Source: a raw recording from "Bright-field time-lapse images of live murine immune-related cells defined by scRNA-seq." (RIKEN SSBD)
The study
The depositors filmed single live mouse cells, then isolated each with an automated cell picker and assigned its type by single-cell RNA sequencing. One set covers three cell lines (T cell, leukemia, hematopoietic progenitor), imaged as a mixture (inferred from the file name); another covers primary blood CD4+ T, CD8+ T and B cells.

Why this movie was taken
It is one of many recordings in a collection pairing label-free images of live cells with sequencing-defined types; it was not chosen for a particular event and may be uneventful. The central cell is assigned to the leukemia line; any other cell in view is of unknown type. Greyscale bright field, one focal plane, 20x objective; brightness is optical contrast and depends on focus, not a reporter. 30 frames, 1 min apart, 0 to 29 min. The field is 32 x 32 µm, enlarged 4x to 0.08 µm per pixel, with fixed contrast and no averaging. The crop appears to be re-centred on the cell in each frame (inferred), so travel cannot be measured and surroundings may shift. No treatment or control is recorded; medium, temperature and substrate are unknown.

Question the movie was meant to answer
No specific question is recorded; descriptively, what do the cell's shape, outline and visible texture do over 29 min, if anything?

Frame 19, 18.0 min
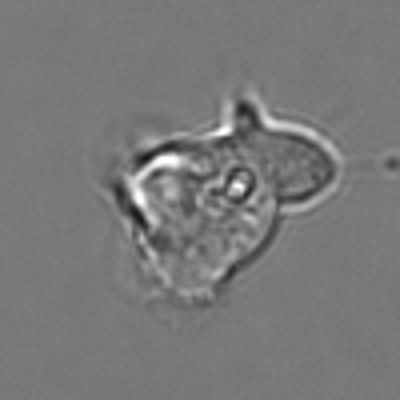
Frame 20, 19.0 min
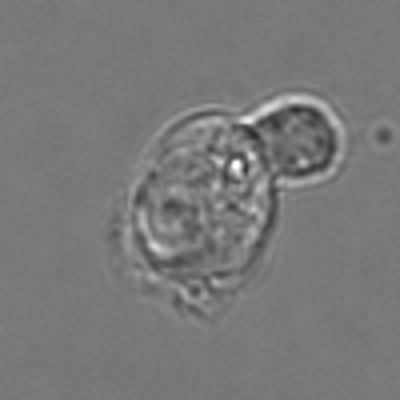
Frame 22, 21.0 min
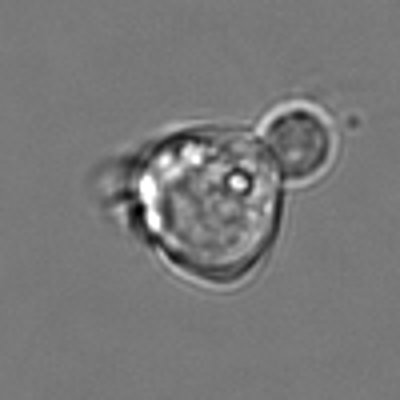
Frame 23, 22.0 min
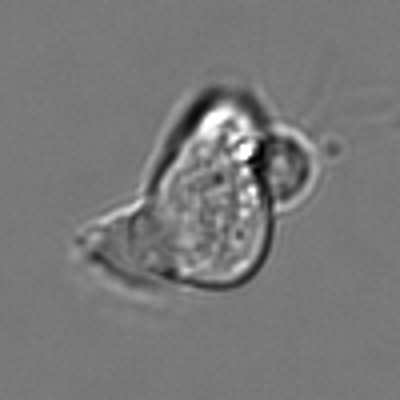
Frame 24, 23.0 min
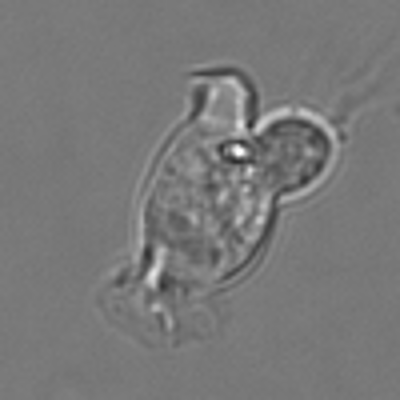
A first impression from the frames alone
Failed side protrusions repeatedly end up beside the neck and vanish as the rear or waist enlarges. Seen three times. (1) A flank arm at 17 min is a short stub beside the neck at 18 min and gone at 19 min, when the rear lobe is rounder and larger. (2) A thick shoulder (22 min) and square flap (23 min) beside the neck are gone at 24 min, when a second smooth lobe sits between body and rear. (3) The granule-filled arm beside the rear at 26 min is a 3 µm bud at the neck at 27 min and gone at 28 min, while the waist is about 7 µm wide. It happens on both flanks. Inference: cortical flow may carry abandoned protrusions rearward, so the rear lobe is fed by recycled membrane and cytoplasm rather than being only a passive tail. The notes treat each remnant separately.

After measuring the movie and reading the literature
Side arms sometimes end beside the cell's tail
In one crawling mouse leukemia cell, two of six lost side arms were followed by a small remnant next to the rounded tail, which resembles familiar crawling behaviour, and measuring the tail gave no reliable sign that lost arms feed it.

What cannot be tested comes first. Frames are one minute apart, the crop is re-centred and nothing is labelled, so no arm can be followed to the neck, anchoring to the dish cannot be checked, and no material can be traced into the tail.

The cell is a polarised leukemia cell with a ruffling front and a round rear lobe on a trailing fibre. The first reader proposed that failed side arms repeatedly end beside the neck and feed the rear.

The shapes are there. An arm at 17 min is replaced by a stub at the neck at 18 min and nothing at 19 min. An arm at 26 min is replaced by a 3 µm bud at 27 min and nothing at 28 min. The 22-23 min shoulder and flap stand beside the neck but come no nearer. So a remnant nearer the neck is seen in two of the reader's three events, and in two of six flank losses in this cell; four of six go without one. "Repeatedly" is too strong. New blebs at the neck are not excluded.

The link to tail growth is not supported. The circle-fit diameter rises at two of six loss steps. The 17-19 min rise, 5.0 to 7.0 µm, starts from a stretched lobe that was 6.25 µm at 16 min. The lobe shrinks slightly at 23-24 and 27-28 min. The largest rise, to 8.2 µm at 8 min, follows no flank loss. Mean change at losses is +0.15 µm against +0.04 µm overall (p = 0.32); refitting with jittered settings gives p = 0.40, with wide uncertainty at 18 and 26 min. Few events mean that a small effect could be missed.

The likeliest account is ordinary crawling, in which arms stall and the body passes them; this is inferred. Fine fibres leave the lobe off the main trail at 20-23 min and 29 min, which would fit attachment, but a control scan finds equally strong ones at 1 and 5 min and none after two other losses. They therefore do not settle it. Projection in one focal plane could also place an arm beside the neck, and cropping cuts the cell at 5, 10-15, 20 and 24 min.

Of five other movies opened, two show polarised cells; one has a single loosely similar flank point without a resolved neck remnant, the other no clear case.

The record does not discuss this. The nearest opened paper, PMC3212573, describes Dictyostelium pseudopods that become side bumps, reach the rear in about a minute and are retracted. PMC3305346 describes front-to-back protrusions. What remains new is only the cell type and tail shape, in one cell.

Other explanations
(a) Arms retract where they stood and stub and bud are new small blebs at the neck: about 20%; fits four of six losses without remnant and the bud's unlike look (small, round, dark with bright halo) compared with the pale broad 26 min arm; not excluded for either remnant. (b) Cortical or membrane flow carries arms rearward: about 10%; would look the same; no marker tracked. (c) Abandoned arms feed the rear lobe: about 3-5%; diameter rises at 2 of 6 loss steps, p = 0.32-0.40, and the largest rise has no loss. (d) Lobe size changes by stretch and recoil, contraction of the body, or height and overlap in projection: compatible with any of (a)-(b) and the best explanation; untested. (e) Artefact: the three shapes are too large and too well outlined to be noise, but one focal plane and projection could place an arm above or below the body visually beside the neck or hide it, and cropping could hide arms.

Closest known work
Nearest: PMC3212573 (opened by passages): Dictyostelium pseudopods convert to side bumps; in crawling cells these stay fixed to the substrate and after about 1 min are in the rear, where they are retracted; in tail-attached and swimming cells they travel to the rear. Same: a side protrusion at the rear that vanishes within about a minute. Differs: amoeba, faster sampling, no bulbous tail. What is left as new: only a mouse leukemia cell with a bulbous tail, 2 remnants in one cell. PMC3305346 (opened by passages): protrusions pass front to back on roughly alternating sides, stationary on the surface when attached, diminishing. PMC9090490 (opened by passages): T cells in collagen; front-widening with uropod retraction, rearward surface motion and lateral protrusions; no stub at the neck in the passages read. Abstracts only: PMC12148041, rearward actomyosin waves in swimming fly cells; PMC11081009, retraction fibres from trailing edges and retracted protrusions.

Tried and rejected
Mask-based neck and lobe segmentation: neck often placed inside the body; areas not used. Tip-cap area: no association (p = 0.29-0.57), but contaminated by trailing beads. Trail beads as a fixed reference: identity not followable across frames. Fibre scan as evidence of anchoring: not specific to arm loss, since equal fibres occur at 1 and 5 min; 6, 8, 9, 27 and part of 28 min could not be scanned fully because the sector leaves the frame. The lower fibre at 28 min is by eye only.

